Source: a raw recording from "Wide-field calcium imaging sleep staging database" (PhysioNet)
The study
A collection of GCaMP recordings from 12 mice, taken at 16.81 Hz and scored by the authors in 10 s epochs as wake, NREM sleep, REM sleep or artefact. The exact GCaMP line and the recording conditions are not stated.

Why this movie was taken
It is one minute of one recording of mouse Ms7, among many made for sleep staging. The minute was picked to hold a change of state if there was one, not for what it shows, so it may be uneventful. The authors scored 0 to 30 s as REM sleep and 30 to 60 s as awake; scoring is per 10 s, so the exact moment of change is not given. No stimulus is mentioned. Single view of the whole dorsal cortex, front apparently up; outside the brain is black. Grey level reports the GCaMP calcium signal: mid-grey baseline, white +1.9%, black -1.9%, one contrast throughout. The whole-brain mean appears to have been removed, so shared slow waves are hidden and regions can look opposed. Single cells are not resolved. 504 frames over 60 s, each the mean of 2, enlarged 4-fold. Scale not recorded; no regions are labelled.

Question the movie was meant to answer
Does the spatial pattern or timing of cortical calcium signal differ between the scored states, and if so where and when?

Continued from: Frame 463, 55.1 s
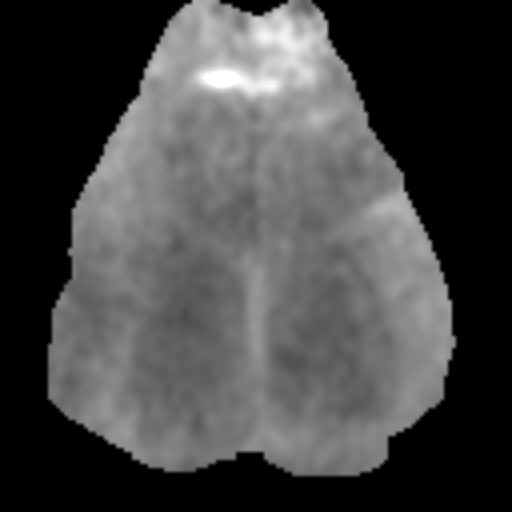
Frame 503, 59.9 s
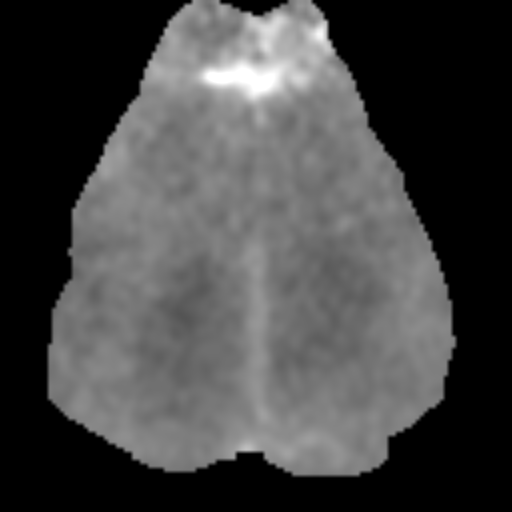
About 25 to 30 s into scored waking, the bilateral fall becomes one-sided, then bilateral again. By 55.9 s one hemisphere recovers while the other dips from frontal to posterior cortex, with a sharp edge at the midline. At 56.7 s the dip persists in medial frontal, central and lateral cortex, perhaps motor and somatosensory, around a dark oblique vein. Lower calcium on one side is possible, but increased blood volume or a slight brain roll could also stop at the midline. By 58.3 s central-to-posterior cortex dips on both sides beside a bright sinus, then weakens by 59.9 s.

The anterior sinus is dark at 57.5 and 59.0 s while its posterior part is faintly bright, so they vary separately. The frontal confluence stays saturated through these cortical changes, again weakening their link. The opposite lateral rise lasts until 57.5 s.

Scored waking thus brings larger, longer regional swings than REM, but no fixed pattern, and blood and movement remain unseparated from calcium.

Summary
GCaMP in the mouse's dorsal cortex reports pooled calcium entry into active neurons and their processes, but blood absorption and brain movement can also change this signal. Thalamic, callosal and neuromodulatory pathways normally coordinate these areas. During most of scored REM (0-30 s), cortex stayed within about 0.3% of the whole-brain mean, with slow weak swells, one-sided until about 14 s and bilateral from about 20 s. The frontal veins reversed sign often. From 23 s one olfactory region darkened.

At about 28 s the probable sagittal sinus turned dark and central cortex on both sides rose. After a brief break at 29.0-29.2 s this pattern held to about 37.6 s: sinus 0.5% low, central cortex 0.2-0.5% high, olfactory region 1-1.5% low. A posterior-lateral margin of one hemisphere then saturated until 40.9 s. At 42-45.5 s lateral, central and posterior cortex, veins and olfactory region swung about once a second. Central-to-posterior cortex then fell on both sides, deepest at 46-48.5 s (0.5-0.75%), as the same margin rose again to about 1%. Weaker dips, some one-sided, continued to 59.9 s, interrupted by strongly dark veins at 53.5-54.5 s.

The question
Yes for this minute, in two steps. The first spans the scored change: dark sinus, raised central cortex and dark olfactory region from about 28 to 37.6 s. The second, from about 42 s, is the larger: fast swings, then bilateral dips in perhaps somatosensory and parietal cortex. The spread of signal across central cortex was about 1.8 times larger in waking than in REM. Posterior cortex stayed near the mean in REM, so the occipital dominance reported for REM in other mice [PMC9653484] is not evident here.

Two other REM-to-wake minutes of this mouse also showed more regional spread in waking (1.3-1.4 times) and a large bilateral shift of central cortex 5-12 s after the scored change. It was downward in one, as here, but upward in the other, so timing repeated better than direction. A NREM-to-wake minute had a similar increase in spread, so it is not specific to leaving REM. One mouse cannot establish a general state effect. Mean removal hides shared activity, and calcium is not separated from blood or movement.

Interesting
1. The pattern at 28-37.6 s begins before scored waking. A shared calcium rise on arousal, with the sinus lagging behind the subtracted mean, would produce it; so would loss of absorbing blood as vessels dilated in REM constrict on waking [PMC7758068]. The brief reversal at 29.0-29.2 s, in which veins brighten as cortex drops, is too fast for vessel dilation. Confidence is moderate that the pattern belongs to the transition, low about its cause. Restoring the global mean and measuring haemoglobin reflectance alongside GCaMP would test it.

2. At 42-45.5 s posterior cortex followed lateral cortex by about a third of a second in each once-a-second swing. This could be a travelling calcium wave, but veins and olfactory region swung at the same rate, so body movement or breathing effort may drive it. Filming behaviour and recording breathing and EEG would separate them.

3. The frontal venous confluence reversed more than 20 times in 30 s of scored REM, but only about six times in waking, mostly staying bright after 40 s. It probably reports venous volume or displacement rather than neuronal calcium. Clipping may hide some waking reversals, and the two other REM-to-wake minutes did not show this quietening, so it is not a state marker. Registering images and imaging a calcium-insensitive fluorophore would identify its source.

